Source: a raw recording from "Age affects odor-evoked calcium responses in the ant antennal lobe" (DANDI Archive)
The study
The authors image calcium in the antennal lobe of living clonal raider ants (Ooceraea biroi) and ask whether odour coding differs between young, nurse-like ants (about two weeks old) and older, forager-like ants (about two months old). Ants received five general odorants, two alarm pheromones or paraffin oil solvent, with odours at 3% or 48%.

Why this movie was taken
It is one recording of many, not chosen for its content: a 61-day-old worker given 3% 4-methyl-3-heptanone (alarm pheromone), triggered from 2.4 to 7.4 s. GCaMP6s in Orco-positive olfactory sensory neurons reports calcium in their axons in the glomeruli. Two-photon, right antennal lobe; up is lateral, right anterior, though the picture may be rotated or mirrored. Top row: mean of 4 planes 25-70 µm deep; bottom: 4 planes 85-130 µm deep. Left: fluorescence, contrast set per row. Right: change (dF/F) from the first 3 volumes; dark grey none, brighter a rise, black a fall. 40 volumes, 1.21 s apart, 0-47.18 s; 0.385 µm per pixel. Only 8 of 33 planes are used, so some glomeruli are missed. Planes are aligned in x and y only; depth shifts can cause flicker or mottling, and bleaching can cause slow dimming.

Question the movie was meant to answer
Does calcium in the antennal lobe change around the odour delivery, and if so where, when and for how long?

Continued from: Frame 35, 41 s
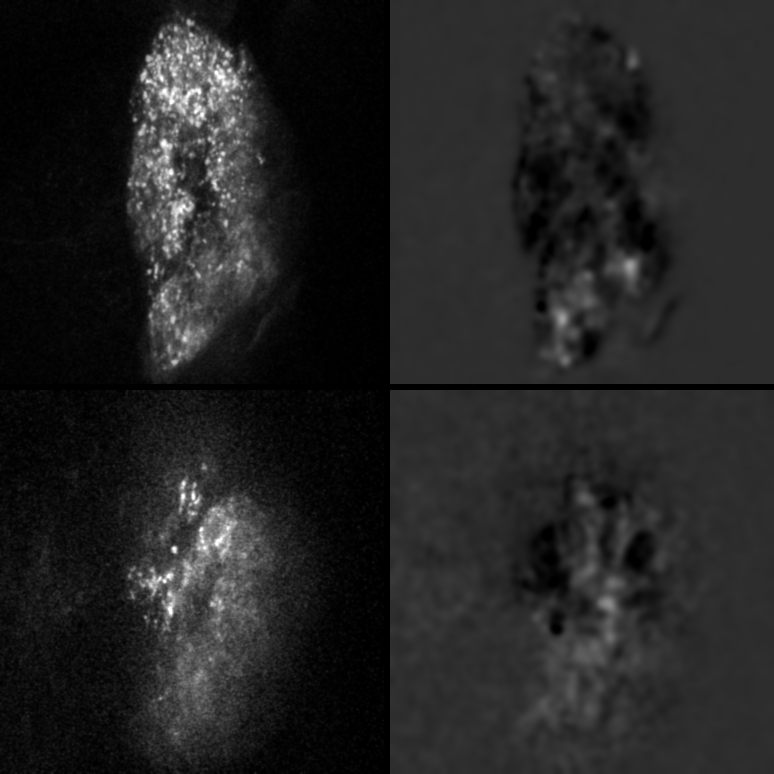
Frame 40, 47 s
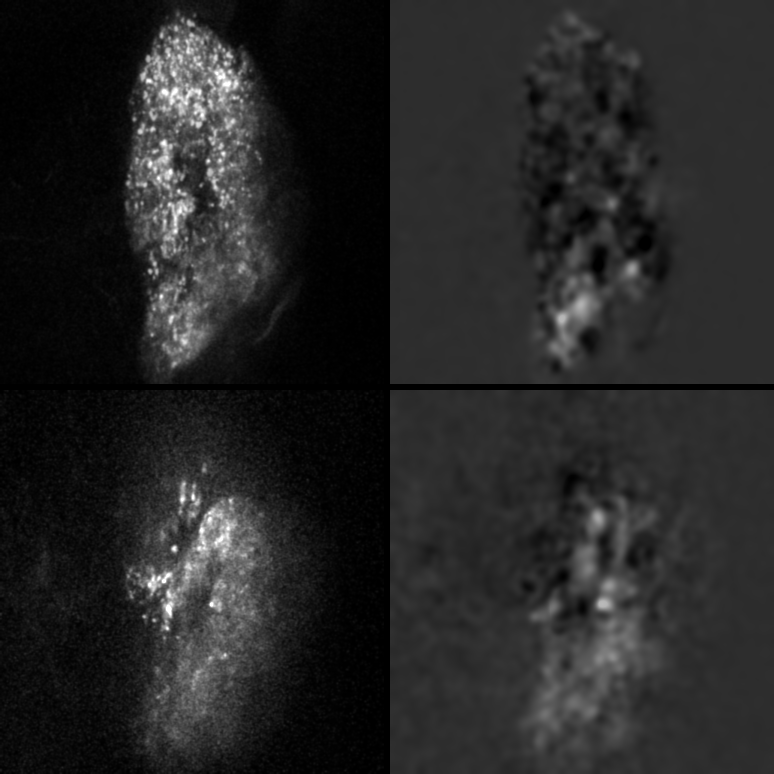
The recording ends with the deep lateral axons close to reference, while the medial lobe keeps gaining signal, about 40 s after the odour command ended. The lateral patch dips about 10% below reference at 42 s, recovers to slightly above it at 44-45 s and settles near it by 46-47 s, with the bundles still visible. The granular band strengthens at 46-47 s, the posterior axon cluster recovers to near reference by 47 s, and the medial terminals reach their highest level, almost 50% above reference. The medial neuropil rises diffusely at both depths, which fits continued slow drift better than odour input, although spontaneous calcium remains possible.

The superficial anterior spot peaks at about 70% above reference at 45 s and is still strong at 46 s, when the strand outside the lobe is displaced toward it, and is weaker at 44 and 47 s, when the strand has moved back. It stays well above reference even then, so a slower gain now underlies the flicker. Movement remains the likelier explanation for the spot, though calcium in one glomerulus could add to it.

Overall, only the lateral patch rose focally and persistently during odour. The same axons rose at the same moment in a second trial with this pheromone and not with isopropanol, so a response to 3% 4-methyl-3-heptanone is probable, while their later rises remain unexplained. No broad glomerular recruitment appeared in the sampled planes.

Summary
Orco-positive sensory neurons carry odour information from the antenna into the antennal lobe, where their axons end in glomeruli. GCaMP6s reports calcium in those axons, so this movie samples the lobe's input. At 0 s, before the trigger, the superficial neuropil was near baseline and one deep lateral patch read below its reference. During 4-methyl-3-heptanone, that patch, which overlaps the axon bundles, rose to a peak near 6 s, about 35-40% above the two resting volumes. It was bright again at 8 s, weaker at 11 s and back near its resting level by 15 s. The same axons brightened again without new odour at 16-19 s, at 31-33 s and at 36-40 s, the last rise exceeding the one during odour. From about 19-25 s, the medial neuropil climbed above reference and stayed there to 47 s, while other superficial neuropil fell. A compact group of deep medial terminals brightened by 35 s and persisted. A superficial anterior spot flickered from 28 s and reached about 70% above reference at 45 s, brightening when a strand outside the lobe slid toward it. Movement and slow tilt probably explain the spot and the medial gain; the late rises of the lateral axons are unresolved.

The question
Probably yes, in one place. Calcium rises in the deep lateral axons in the volume that begins at odour onset, peaks near 6 s, outlasts the command (still raised at 11 s) and is back near rest by 15 s, so the first rise lasts roughly 9-12 s. A second trial of the same ant with the same dose shows the same step in the same volume and a peak near 5 s, and a trial with 3% isopropanol shows no rise there. Against a secure answer, onset overlaps the reference period, movement is visible throughout, the isopropanol trial may sit at a slightly different depth, and the patch rises again at 16-19 s (more weakly), 31-33 s and 36-40 s (more strongly at its peak). No broad recruitment appears in the sampled superficial or deep planes during odour; the superficial lateral end brightens slightly at 5-6 s, but a similar rise occurs with isopropanol. The medial rises at 35 and 47 s come too late to count as a clear response. Responding glomeruli in unsampled planes could have been missed.

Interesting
The deep lateral axons brighten repeatedly after the odour. They also do so in the repeat pheromone trial, including at 13-19 s, but fluctuate less with isopropanol. Their puncta brighten in place and do not follow the sideways movement that drives the superficial spot, so bursts of firing after pheromone, or pheromone lingering at the antenna, are as likely as depth movement. Confidence in either is low. A calcium-insensitive red label in these axons, full-depth registration and solvent trials would separate them.

The compact deep medial terminals stay raised from about 33 s to the end. This could be lasting spontaneous or delayed activity in one glomerulus, but different tissue entering the planes is likelier. Confidence in an activity explanation is low. Tracking that glomerulus through all 33 planes, and repeating odour and solvent trials, would test it.

At rest, the lateral superficial neuropil holds dense bright puncta, while the anteromedial part looks smoother and dimmer throughout. Sensory terminals may differ in size, packing or GCaMP6s level between glomerular groups. The difference is clear, but its cause is uncertain, because depth and scattering could contribute. Anti-GFP and synaptic staining of the same lobes would test this.

